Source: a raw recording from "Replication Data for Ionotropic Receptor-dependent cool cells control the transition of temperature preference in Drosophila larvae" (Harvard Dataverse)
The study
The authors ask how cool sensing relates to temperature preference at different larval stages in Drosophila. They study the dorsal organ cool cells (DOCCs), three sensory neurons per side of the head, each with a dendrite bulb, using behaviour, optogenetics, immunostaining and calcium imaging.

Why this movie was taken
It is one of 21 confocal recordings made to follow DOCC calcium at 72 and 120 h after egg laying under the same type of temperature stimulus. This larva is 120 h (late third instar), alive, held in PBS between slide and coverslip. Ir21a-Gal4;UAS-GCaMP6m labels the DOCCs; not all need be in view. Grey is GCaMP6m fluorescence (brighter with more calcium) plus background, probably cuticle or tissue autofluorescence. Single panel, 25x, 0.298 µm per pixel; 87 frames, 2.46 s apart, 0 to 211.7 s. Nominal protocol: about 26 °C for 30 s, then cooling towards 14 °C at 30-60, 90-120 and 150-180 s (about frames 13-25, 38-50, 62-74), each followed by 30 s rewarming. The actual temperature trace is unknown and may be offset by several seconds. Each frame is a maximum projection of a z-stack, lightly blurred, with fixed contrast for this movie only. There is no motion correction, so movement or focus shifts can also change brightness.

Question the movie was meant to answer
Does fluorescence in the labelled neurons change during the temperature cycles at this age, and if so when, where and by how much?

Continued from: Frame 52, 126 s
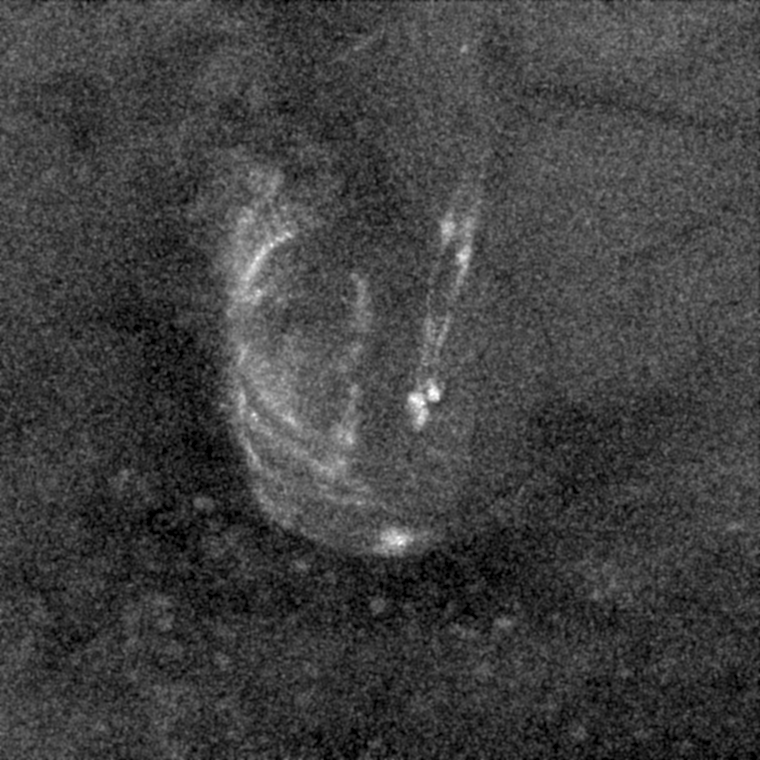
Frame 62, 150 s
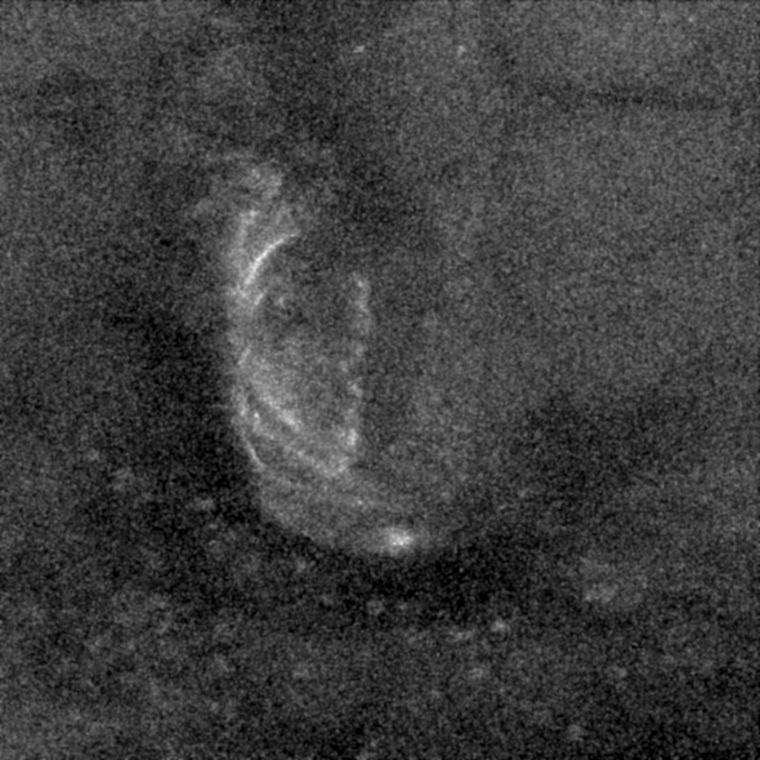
The cool cells switch off for a second time, most likely because rewarming has closed the cold receptors and calcium is being cleared. The first two somata weaken by 130 s while the bulbs and third soma are still bright. The bulbs then fall steeply by 133 s, leaving the third soma faint at 138 s and only the bulbs clear at 143 s; by 150 s the whole set is lost in background. The bulbs probably outlast the somata because they started brighter.

The step to 133 s is not clean, because the marginal cuticle spot dips with the bulbs. The spot then recovers and stays intense from 138 to 145 s while the neurons keep fading and the ridges largely hold their pattern, so calcium is the better explanation for the overall fall. A softening of the spot at 150 s leaves room for a small depth effect at the end.

The first soma reaches half its peak at about 129 s, the third at about 137 s, and the bulb farthest back is the slowest of its cluster. The same cell therefore lags a second time. In other work, the most anterior cool cell, the B-type, is the slower responder [PMC11459462], and the third soma has that position.

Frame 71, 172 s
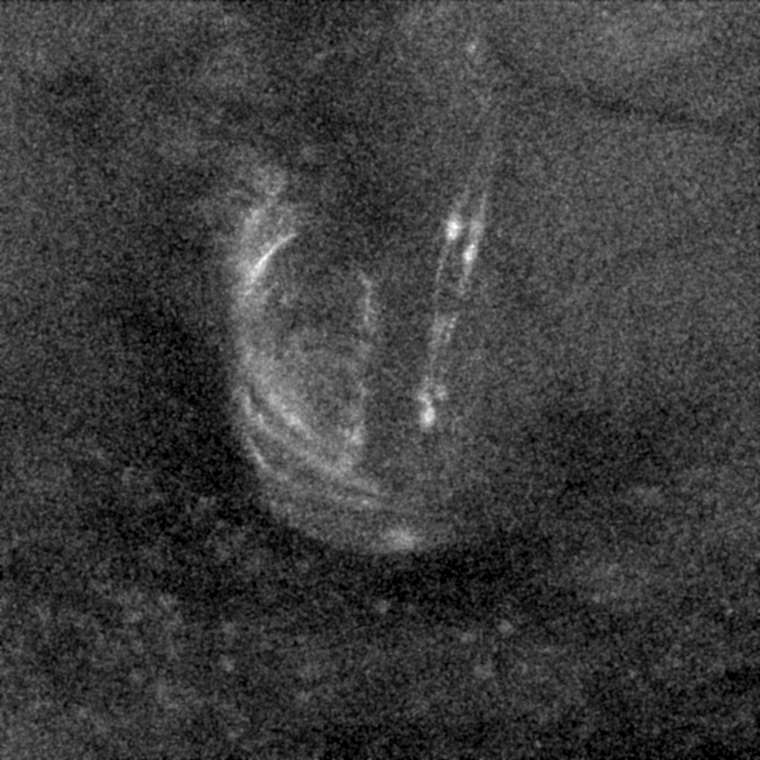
The cool cells respond to cooling a third time, so two full cycles have not exhausted them. They stay near background to 162 s. At 165 s, GCaMP6m faintly shows the second soma and an axon-like process; by 167 s all three somata are rising and one bulb is visible, and by 172 s all are brighter, with three bulbs. The first soma returns close to its second-cycle level. The cuticle ridges mostly persist and the marginal spot stays dim through this rise, favouring calcium. The front bulb follows the somata closely, while the one farthest back is again slowest, though depth could hide it because the front margin has faded.

Onset now comes 12 to 15 s after the nominal step, later than in either earlier cycle. Other larvae recorded under the same protocol, including a 72 h animal, show a similarly late third rise, so this delay is probably not fatigue peculiar to this larva. It could come from the temperature actually delivered, for instance slower cooling of the slide, or from a general need for stronger cooling after earlier cycles.

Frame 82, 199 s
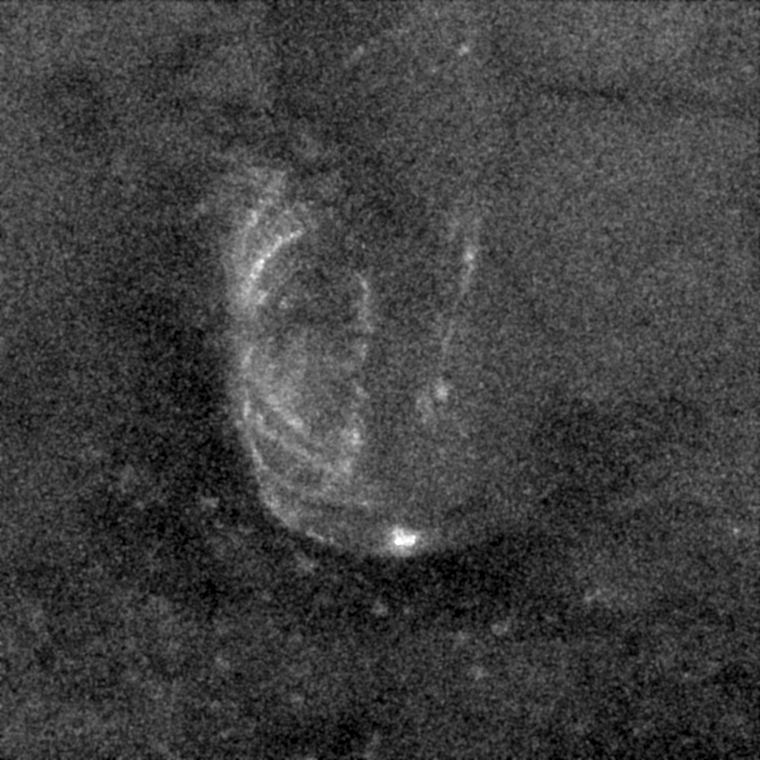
The cool cells begin a third switch-off as the head rewarms, but they do not let go together. All three somata and bulbs stay raised to about 182 s, consistent with continuing receptor current. The first soma and the two front bulbs are weaker by 187 s, reach about half their peak near 190 s and fade to near background by 199 s. The third soma instead is brightest at about 185 s and the bulb farthest back at about 190 s; at 199 s they remain, dimmer, joined by one thin dendrite, so they probably belong to the same cell.

That cell has now lagged in all three cycles, its soma falling some 8 to 11 s after the first. Its forward soma and short dendrite, about 42 µm against 51 to 56 µm for the others in projection, fit the B-type cool cell of other work, which is the most anterior and typically slower [PMC11459462]. The marginal cuticle spot brightens throughout the fall, so a tilt could still be helping to keep this cell in the stack.

The first soma stayed above half its peak for only about 21 s, against 46 s and 29 s in the earlier cycles.

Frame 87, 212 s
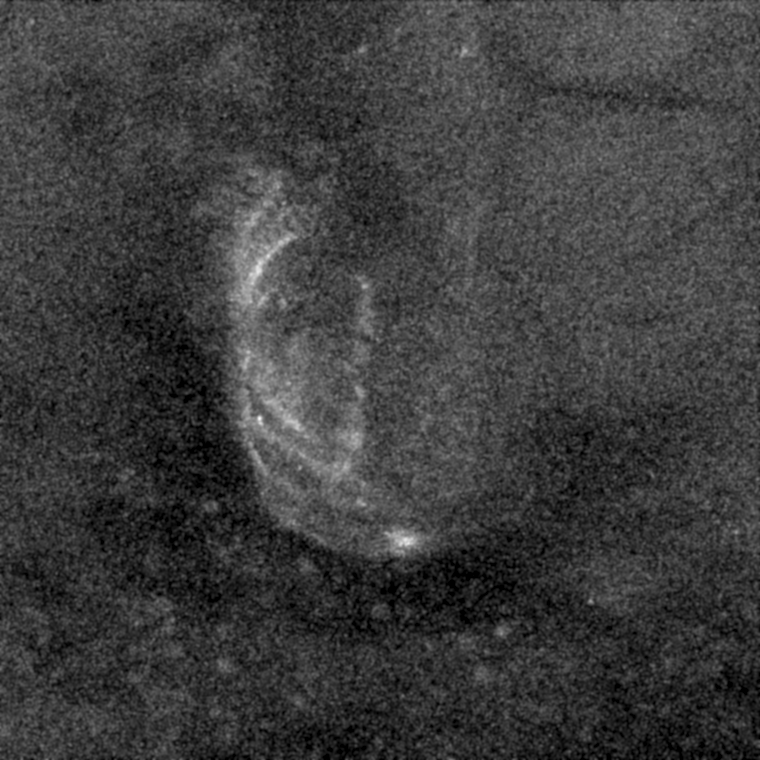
The cool cells finish their third switch-off as the last active one clears its calcium, probably because rewarming has shut its receptor current. The third soma and its dendrite are much weaker at 202 s and all but gone by 204 s. The bulb farthest back outlasts them, a remnant at 207 s and lost by 209 s, so all labelled cells end near background. This cell lagged the others in this cycle, but it did not stay on.

The marginal cuticle spot also dims, mainly to 207 s, so depth may exaggerate the loss. It then changes little while the last trace of the bulb fades and the main ridges persist, which favours calcium.

Overall, these late third instar cells show three reversible responses, in somata, dendrites and bulbs. The first soma peaks at about 70 to 75% of its first-cycle level in the second and third responses. The first peak is partly saturated, so the true drop may be larger, and depth shifts make these figures approximate.

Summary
In other work, cooling depolarises the dendritic bulbs of the dorsal organ cool cells through ionotropic receptors, and warming lowers their calcium [PMC5052030, PMC4851551]. Here, GCaMP6m reports calcium rising reversibly through these neurons three times, most likely driven by the temperature cycles. The three cells are already partly active at 0 s and fall to a quiet baseline by about 10 to 12 s. In the first cycle, two somata, a dendrite and bulbs brighten by 32 to 34 s, and the third soma follows at 39 to 42 s. Calcium stays raised past the nominal end of cooling, falls from about 71 s and is near background by 94 s. The second rise appears by 101 s, is largely held to 126 s and clears by 150 s. The third appears at 165 to 172 s, holds to about 182 s and clears by 209 s. In every cycle the third soma, the most anterior, switches off about 8 to 11 s after the first. The head also shifts in depth throughout, but neurons often change while most cuticle ridges persist, favouring calcium.

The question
The movie answers this largely. Fluorescence changes with each cycle at 120 h: the first soma reaches half its peak at about 32, 100 and 168 s (frames 14, 42 and 69) and falls back through half at about 78, 129 and 189 s (frames 33, 53 and 78). The changes occur in somata, dendrites, axon-like processes and, most strikingly, bulbs. Size can be given approximately. Peaks are around ten times the faint residue left at the warm trough, which is close to noise. The first soma reaches about 70 to 75% of its first peak in the second and third responses; the first is partly saturated, so the true drop may be larger, and depth shifts add error. Exact timing against temperature is unresolved because the true trace is unknown. One larva also cannot show an age effect.

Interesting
1. The cells were probably active at the start. All three somata are visible at 0 s, and the first loses about 40% of its signal by 2 s while the marginal cuticle spot is unchanged; they keep fading after that spot dips and recovers. The head may have been settling from a cooler temperature. Moderate to high confidence for calcium, low for the cause. Test with a longer warm baseline and a recorded temperature.

2. The third soma and the bulb farthest back are probably one slower cell, late to switch off in all three cycles. The soma is late to switch on clearly only in the first, though the bulb is slow each time. The forward soma and short dendrite match the B-type cool cell, which responds later than the two A-type cells and starts at a lower temperature during cooling [PMC11459462]. A lower threshold alone should make it switch off earlier on warming, so lateness at both ends suggests slower calcium dynamics. Another 120 h larva also shows the most anterior soma lagging. Moderate confidence, given tilt. Test with a calcium-independent red marker, an A-type marker and slow temperature ramps.

3. Onset slips from about 2 s to 6-11 s and then 12-15 s after nominal cooling, and the first soma stays above half its peak for 46, 29 and 21 s. Three other 120 h larvae and one 72 h larva show the same late onsets and also a shorter third than second response, so the pattern is neither peculiar to this animal nor clearly tied to age. The delivered temperature may drift, or the cells may adapt. The slip is fairly certain, its cause is not. Test with a thermocouple at the head and varied rest intervals.

